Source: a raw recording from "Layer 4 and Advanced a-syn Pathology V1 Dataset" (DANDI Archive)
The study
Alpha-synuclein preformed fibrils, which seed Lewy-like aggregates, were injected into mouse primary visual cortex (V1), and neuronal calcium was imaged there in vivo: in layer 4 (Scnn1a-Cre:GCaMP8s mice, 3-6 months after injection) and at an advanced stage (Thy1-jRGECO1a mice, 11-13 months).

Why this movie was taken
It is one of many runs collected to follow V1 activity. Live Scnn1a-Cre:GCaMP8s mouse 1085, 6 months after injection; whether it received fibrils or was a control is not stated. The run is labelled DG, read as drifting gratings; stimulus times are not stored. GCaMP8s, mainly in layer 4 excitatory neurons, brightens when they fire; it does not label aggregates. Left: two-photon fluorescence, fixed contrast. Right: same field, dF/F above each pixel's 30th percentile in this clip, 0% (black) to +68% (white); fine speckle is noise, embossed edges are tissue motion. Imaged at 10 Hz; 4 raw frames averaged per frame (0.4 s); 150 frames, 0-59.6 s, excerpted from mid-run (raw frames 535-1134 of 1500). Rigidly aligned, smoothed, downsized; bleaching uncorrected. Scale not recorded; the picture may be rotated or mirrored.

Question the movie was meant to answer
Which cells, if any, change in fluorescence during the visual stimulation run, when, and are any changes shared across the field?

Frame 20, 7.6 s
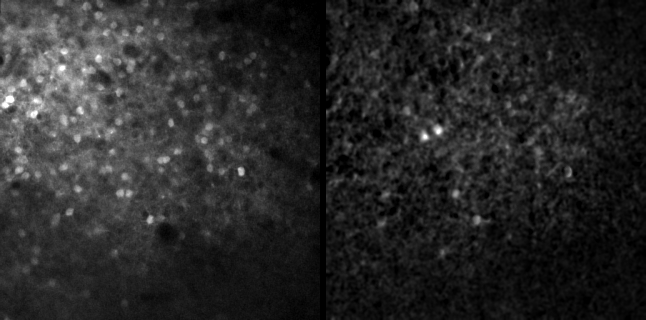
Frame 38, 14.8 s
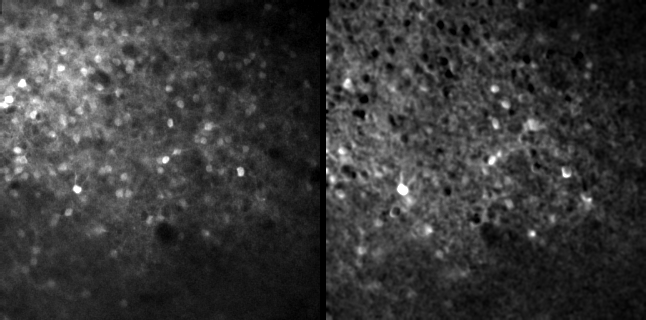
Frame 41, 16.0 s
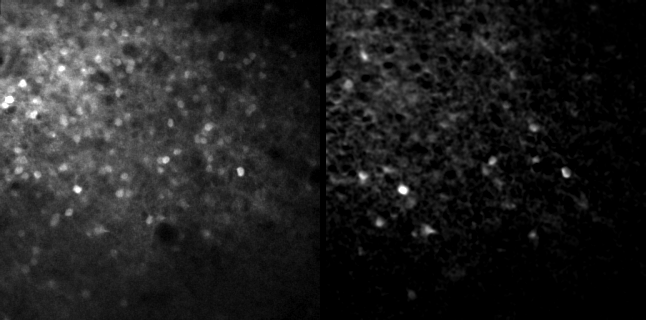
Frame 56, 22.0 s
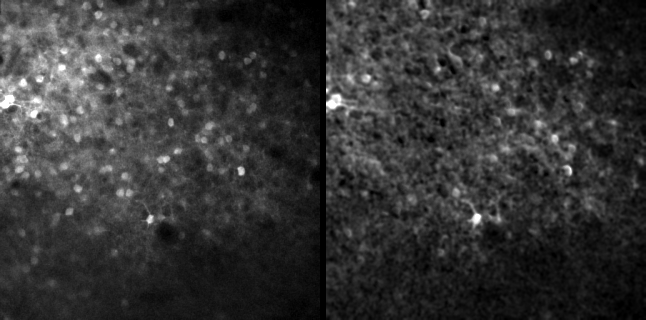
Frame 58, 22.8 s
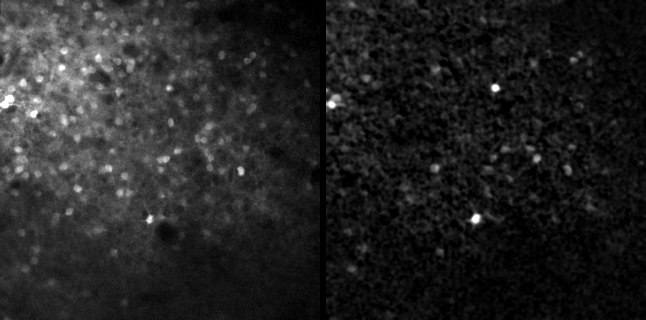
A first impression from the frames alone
Some shared rises look fractionally even, others favour dim tissue: they may not share one origin. The rise at 10.0 s raises the vessel lumen and neighbouring tissue by similar fractions, as expected if light scales with local fluorescence. At 3.2, 38.4-38.8 and 42.4 s the raised dF/F instead favours dim tissue. A small additive light source, such as stimulus-screen light reaching the detector, would give the largest fractional change where resting fluorescence is lowest and would be paced by the stimulus. Real regional or retinotopic activity is the competing explanation. Shared rises in the spontaneous run argue against screen light as the cause of all of them.

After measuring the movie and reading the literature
Regional brightening in dim visual cortex, not stray light
Once in a one-minute movie the dim lower part of the imaged visual cortex brightened by about 30% while the bright part rose 8%; the rise scaled with the tissue's own glow, which fits local nerve activity better than light leaking from the stimulus screen.

What cannot be tested comes first: there is no laser-off recording, stimulus timing, retinotopic map or calcium-insensitive label, so neural origin and trigger are inferred.

The reader saw shared rises favouring dim tissue and asked whether screen light was being added. Of four named moments, one is a strong rise of that kind. At 38.4 s the lower field brightened by about 31%, its largest value of 150 frames, while the bright upper left rose 8%. It happened in 1 of 15 four-second cycles. At 3.2 and 42.4 s the lower field was at its ordinary level, 74th and 68th of 150, and the bright area was low; the display, measured from a 30th percentile and black below it, made this look like a dim-tissue rise. The 10.0 s rise is near-even.

The proposed regression does give a large intercept at 38.4 s (18.9), but dim tissue lies mostly in one region. At matched brightness the bottom rose 24.9 units and the upper right 8.8. Fine structure in the bottom grew in proportion (0.252 against 0.261), which added light cannot do. With gain free to vary over the field the intercept is -1.7 [-3.8, 1.0]. Across the 30 frames with the largest dim-tissue rise, all 30 keep a slope over half the rise. Similar regional differences occur in 4 of 5 other movies, including the spontaneous run. I read the event as regional activity, mostly diffuse.

Several results point the other way. At 3.2 s the dim tissue's 5-unit offset has no fine-structure slope (0.002). Other frames keep offsets of 4-5 units. The residual intercept carries a 4 s rhythm in grating runs but not in the spontaneous run, and the 3-month run has a positive dim-tissue intercept. A few units of screen light, or out-of-focus activity, could do this; I cannot separate them. Structural correlation dipped slightly at 38.4 s, so a small depth shift stays possible.

Processing: four-frame averaging and one rigid shift per frame cannot make a regional rise lasting several frames. Clipping at black affects the top right (19.5% of values) but not the matched tile medians. The percentile baseline did create the 3.2 and 42.4 s impression. The excerpt is one minute of 150 s, so how rare the event is in the run is unknown.

Grating-driven coherent neuropil is known (PMC5519560). One mouse of unknown treatment says nothing about synuclein.

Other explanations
1. Screen light as main cause at 38.4 s. For: whole-field intercept 18.9; 4 s rhythm. Against: threefold difference at matched brightness, fine-structure scaling, spatial-gain intercept near zero. About 2%.
2. Small added light in some frames. For: residual intercepts f9 3.8, f20 5.4, f39 4.5, f70 4.3, f109 4.8; flat f9 slope; a 4 s component in the residual intercept in main (1.46 units vs 0.29 at other frequencies) and other grating runs (0.59-3.24) but 0.12 in the spontaneous run; run 1085-3m dimmest-tissue intercept 1.28 [0.87, 1.71]. Against: in 4 of 5 grating runs, main included, the dimmest 30% of tiles give a 4 s intercept interval spanning zero (main 0.45 [-0.20, 1.67]; a 3-unit on/off light adds 1.94); out-of-focus activity gives the same sign. About 25%, and not separable here.
3. Light in part of the scan. For: roughly horizontal border. Against: lasts several frames, starts on one side, scales with F. About 2%.
4. Focus shift or tilt. About 8%.
5. Blood absorption. GFP changes compared in PMC12119086 are near 2% and gratings lowered GFP. About 3%.
6. Wrong dark level. Lumen-ring slope implies about 180 (inference).

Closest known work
Nearest: PMC5519560 (opened passages): mouse V1 layer 2/3, moving gratings; neuropil strongly visually driven and coherent, falling gently to 200 um. Same: shared neuropil signal during gratings. Differs: layer 2/3, other indicators; the passages read do not show a single regional event or an added-light regression. Left as new: only this one regional event in a layer 4 line and the test excluding screen light as its main cause.
PMC12119086 (opened passages): vessel and neuropil ROIs move alike for some sensors; screen light avoided by showing the stimulus at scan turnaround. Differs: about 2% scale; GFP falls to gratings.
PMC8643497 (opened passages): fibril-seeded mice, somatosensory layer 2/3, raised activity and synchrony. Not this question.
PMC5823956 (search abstract only): out-of-focus neuropil contaminates ROIs.
PMC5370321 (search abstract only): regional colour preference in V1.

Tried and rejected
Whole-field intercept as a light test: rejected, as region and brightness covary. Whole-field 4 s intercept of 4.56: rejected, as the relation curves toward the origin. Bottom-strip regressions: f97 slope 0.236 [0.183, 0.339], intercept 6.2 [-2.9, 12.7]; f98 0.160, 6.9 [-1.1, 11.8]; f107 0.084, -2.4; f9 0.002, 4.8 [3.2, 6.9]. Mouse 1004 residual intercept is noisy (SD 8.8) and not interpreted. In the top-right region 19.5% of pixel values are clipped at display black (bottom 0.1%), so its own dF is understated where darkest; the matched-brightness comparison uses tile medians at F about 80, above the clip. Checks were failed scripts.

